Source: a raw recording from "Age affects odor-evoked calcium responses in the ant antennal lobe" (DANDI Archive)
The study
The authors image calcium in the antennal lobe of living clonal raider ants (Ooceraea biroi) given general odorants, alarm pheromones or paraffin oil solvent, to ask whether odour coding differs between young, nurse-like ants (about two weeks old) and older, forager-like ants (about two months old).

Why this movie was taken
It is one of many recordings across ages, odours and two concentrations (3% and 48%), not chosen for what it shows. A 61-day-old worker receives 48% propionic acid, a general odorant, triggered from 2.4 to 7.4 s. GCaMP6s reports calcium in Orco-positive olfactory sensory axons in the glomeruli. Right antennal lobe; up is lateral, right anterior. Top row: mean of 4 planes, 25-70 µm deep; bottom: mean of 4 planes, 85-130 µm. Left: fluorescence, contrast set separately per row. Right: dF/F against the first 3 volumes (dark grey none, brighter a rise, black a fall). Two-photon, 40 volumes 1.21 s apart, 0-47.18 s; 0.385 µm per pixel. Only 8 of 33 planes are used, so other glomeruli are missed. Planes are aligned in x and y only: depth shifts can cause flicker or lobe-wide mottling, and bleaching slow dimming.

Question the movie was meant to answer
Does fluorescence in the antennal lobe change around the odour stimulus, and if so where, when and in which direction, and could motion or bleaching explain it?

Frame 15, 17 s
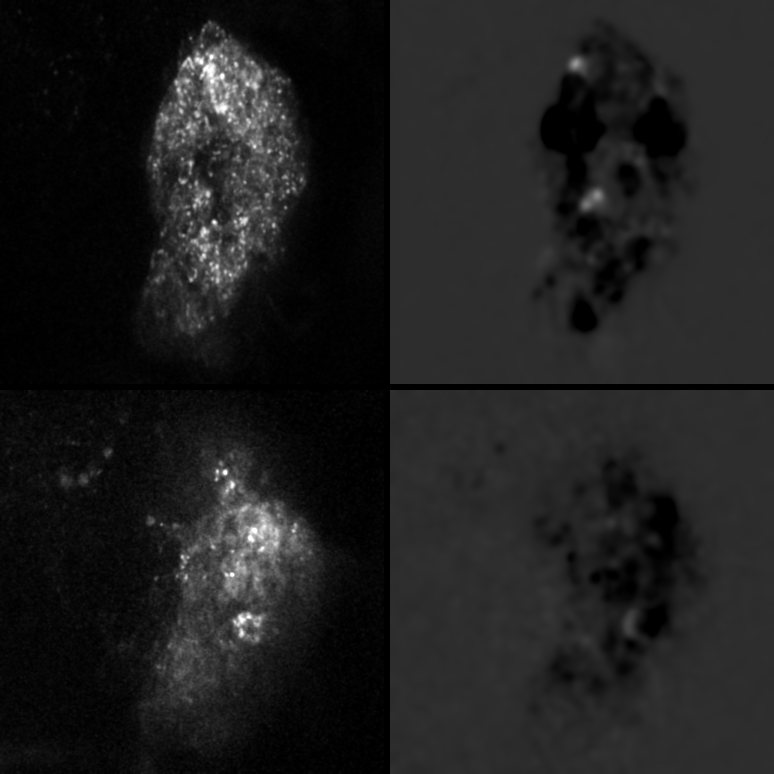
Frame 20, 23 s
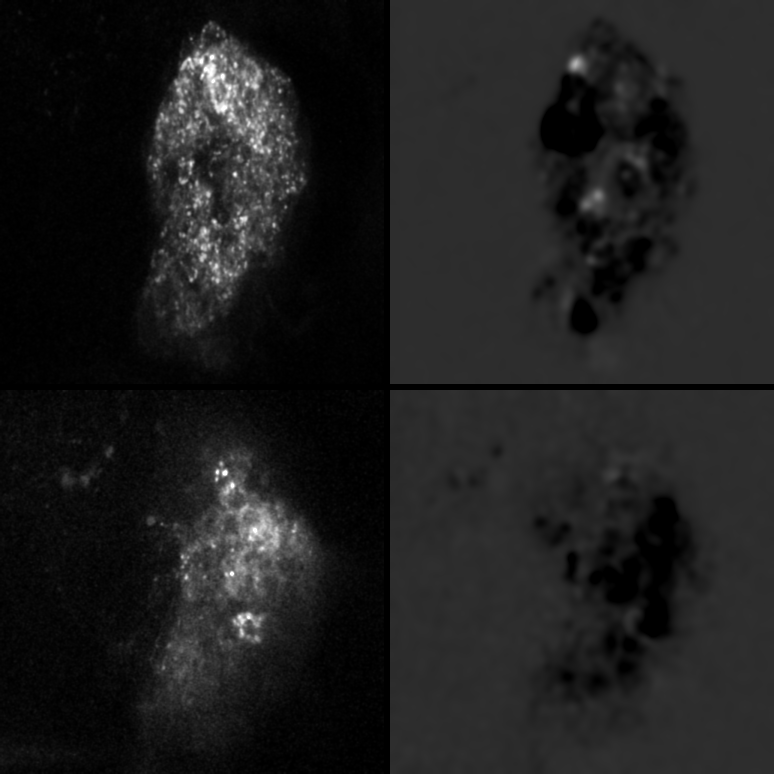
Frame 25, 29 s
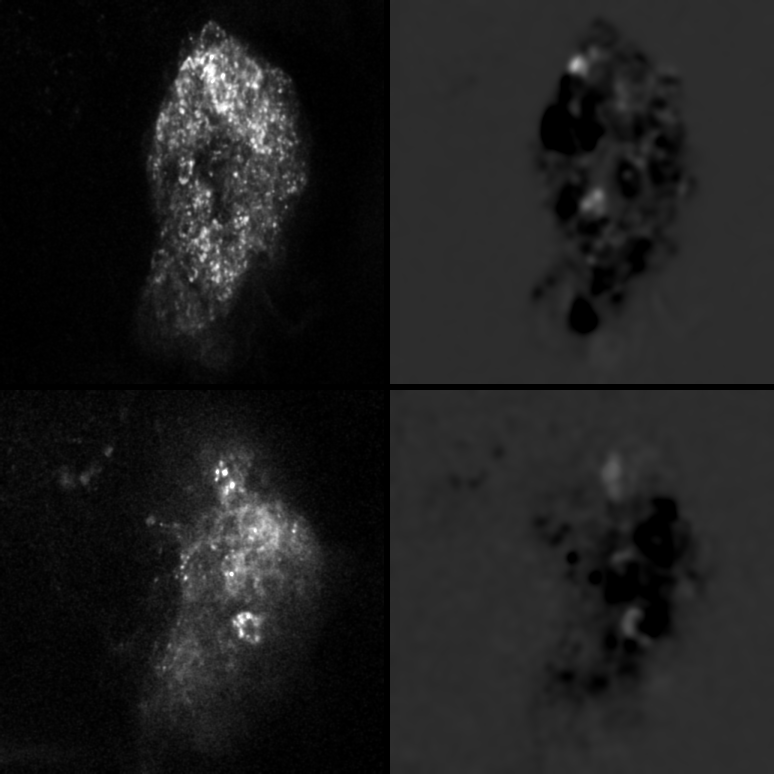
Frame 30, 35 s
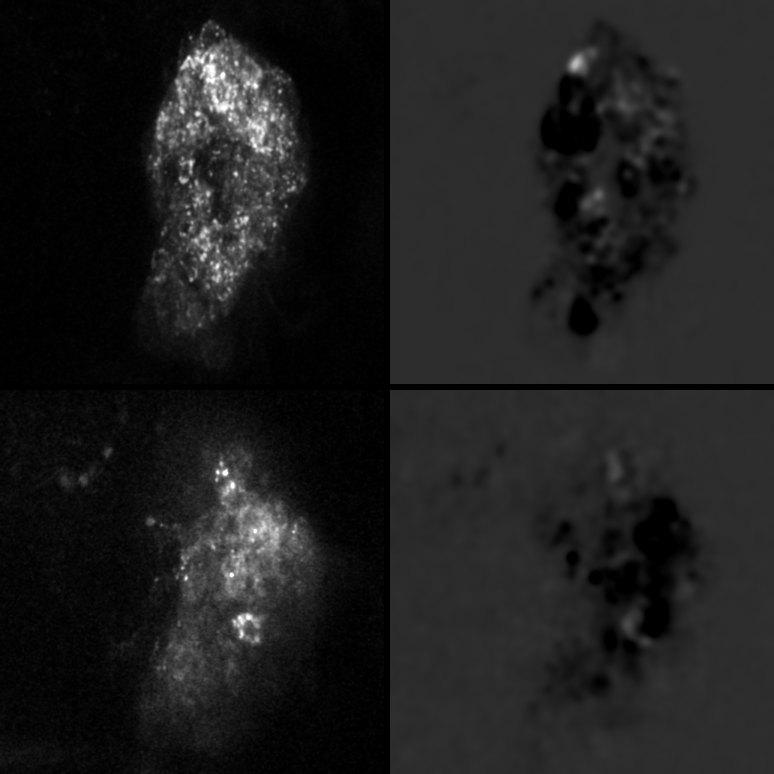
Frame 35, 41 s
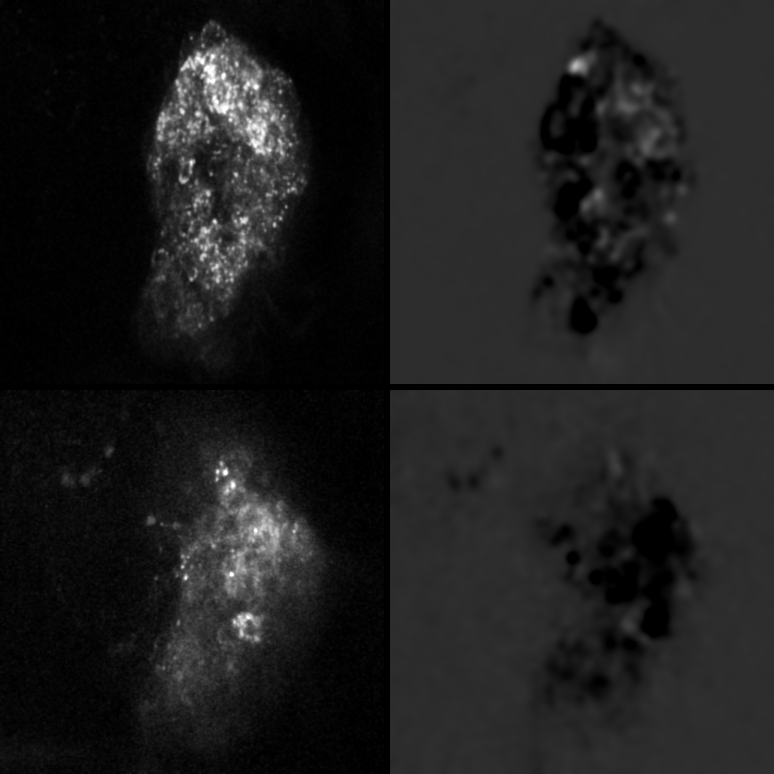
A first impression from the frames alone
The anterior territory regains its signal within its old outline and passes baseline while its posterior counterpart stays low. Seen: the solid fall is deepest at about 15-17 s, starts lifting near 19 s, breaks into fragments by 23-29 s, is near baseline at 35 s, and becomes a bright ring or patch at 41-47 s. The notes give about 45% below baseline, then 10-20% above. Bleaching cannot restore signal. Inference: suppression lifted at different times in different glomeruli, perhaps with rebound. A rebound more than 30 s after odour would be unusual, and drift in depth could bring brighter axons into the section.

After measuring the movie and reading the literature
One odour-dimmed brain area recovers before another
In one older ant, in both propionic acid trials examined, calcium signal in two patches of the smell centre dropped by about a third or more, and the front patch returned to its starting level within the 47 s recording while the rear patch stayed low; this was not seen in two other ants, and a true overshoot above the start was not established.

The reader saw an anterior patch lose signal after propionic acid, regain it and pass baseline while a posterior patch stayed low. The fall, return and lag are there in this ant; the overshoot is not secure, and depth motion is not excluded.

The anterior territory falls 40% by 15.7 s, is half-recovered at a median of 27.8 s and is within a few per cent of its start from about 36 s. The posterior territory falls 36% and ends 23% down. The same ant's other propionic acid trial repeats this order, and swapping masks between trials keeps it. Given ethanol, the same territories only decline with the rest of the lobe. But 0 of 2 other ants given propionic acid show a fall with return, so the count is 2 of 2 trials in 1 of 3 ants.

Could the averaging of four widely spaced planes, with depth uncorrected, produce it? Lobe texture does drift, and a curved function of drift fits the anterior trace well (R2 0.74 and 0.84), which speaks against me, though any smooth dip fits such a curve. For calcium: in the main trial the anterior texture returns towards its starting pattern as the surround keeps departing, although the repeat does not clearly show this; and shallow and deep slabs summed still fall 35% and return to -5%. Twenty-five of 33 planes are unseen. Bleaching cannot restore signal, but it may exaggerate the posterior deficit, which shrinks to 13% after dividing by the rest of the lobe.

The whole territory ends 0.3% above frame 1. Two of three late bright patches lie outside the old outline, and in the repeat the excess is largest in pixels that began dim, as expected if bright axons drift in. One compact patch inside does go from -37% to +22%, so local rebound remains open.

Seen: fluorescence falls and returns at different times in two places. Inferred: tonically active sensory axons are inhibited and released at different times. Receptor or presynaptic cause is untested.

The source reports very small negative deflections to propionic acid in two glomeruli of young ants. In flies, propanoic acid gives negative antennal-lobe responses, sometimes followed by off responses. What may be new is the size, the duration and the unequal recovery in an ant, in one animal. All 33 planes with depth correction, the third repeat and solvent trials would decide.

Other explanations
1. Depth drift makes the late overshoot: about 75%. FOR: two of three late patches lie outside the outline; in the repeat dim pixels end +34% and bright ones +8%, and its main bright region is only 26% inside the mask. AGAINST: one compact patch, 82% inside, goes -37% to +22%.

2. Depth drift makes the whole fall and return: about 20%. FOR: depth is uncorrected, planes are 15 µm apart, and curved functions of drift fit the traces. AGAINST: same site in 2 of 2 trials; texture returns in the main trial only locally; the sampled slabs show no exchange.

3. Bleaching: under 3% for the recovery, which it cannot cause. It may contribute to the rest-of-lobe -13% and to part of the posterior deficit: divided by the rest of the lobe, the posterior patch ends only -13% in the main trial, with half-recovery at 46 s, and -18% in the repeat.

4. True rebound: about 15%. FOR: the repeat ends +18%. AGAINST: the main trial only reaches its frame-1 level; incoming structure in the repeat.

5. The posterior patch is not slower but bleached or shifted: about 35%. FOR: item 3 and its own texture drift. AGAINST: it lags the anterior patch in both trials even after normalising (24 against 46 s; 19 s against never).

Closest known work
Nearest: PMC5960692 (opened, passages), Drosophila. Acetic and propanoic acid induced negative calcium responses in some antennal-lobe glomeruli during the stimulus, sometimes followed by positive off responses; receptor-neuron axons and projection-neuron dendrites were recorded for 20 s. Same: odour, sign, antennal-lobe calcium. Left as new: an ant, a fall that bottoms about 8 s after the stimulus window, and unequal recovery over tens of seconds in two territories, in one animal.

PMC11265976 (source, opened): very small negative deflections in G2 and G3 of young ants; differs in size, age and recovery timing.

PMC5676773 (opened, passages): odours inhibit Drosophila sensory neurons by reducing constitutive receptor activity; a possible mechanism, not tested here.

PMC6957311 (not opened, abstract only): odour-evoked inhibitory maps in Drosophila.

PMC2841603 (not opened, abstract opening only): odour calcium imaging in a carpenter ant.

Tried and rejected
- Scattered noise: rejected by tile ranking and odd/even frames.
- Choosing the mask at its own trough: rejected by swapping masks between trials. The masks overlap only partly (IoU 0.53 anterior, 0.60 posterior), and the repeat's anterior fall shrinks to -22%.
- In-plane misalignment: rejected, at most 0.4 px.
- Exchange between shallow and deep slabs: not found in 8 sampled planes; 25 planes unseen.
- Drift regression: inconclusive and partly adverse.
- Rebound of the whole territory: not supported in the main trial.
- Specificity of the tile test: one tile of 84 also passes in the ethylpyrazine movie.
- Generality across ants: came out negative, 0 of 2.
- Trial order: not available in the truncated record, so carry-over from earlier odours is untested.
- Projection and averaging: each slab averages 4 planes 15 µm apart, so depth motion could fade or brighten a patch; display clipping is excluded for the traces, which come from the fluorescence panel.

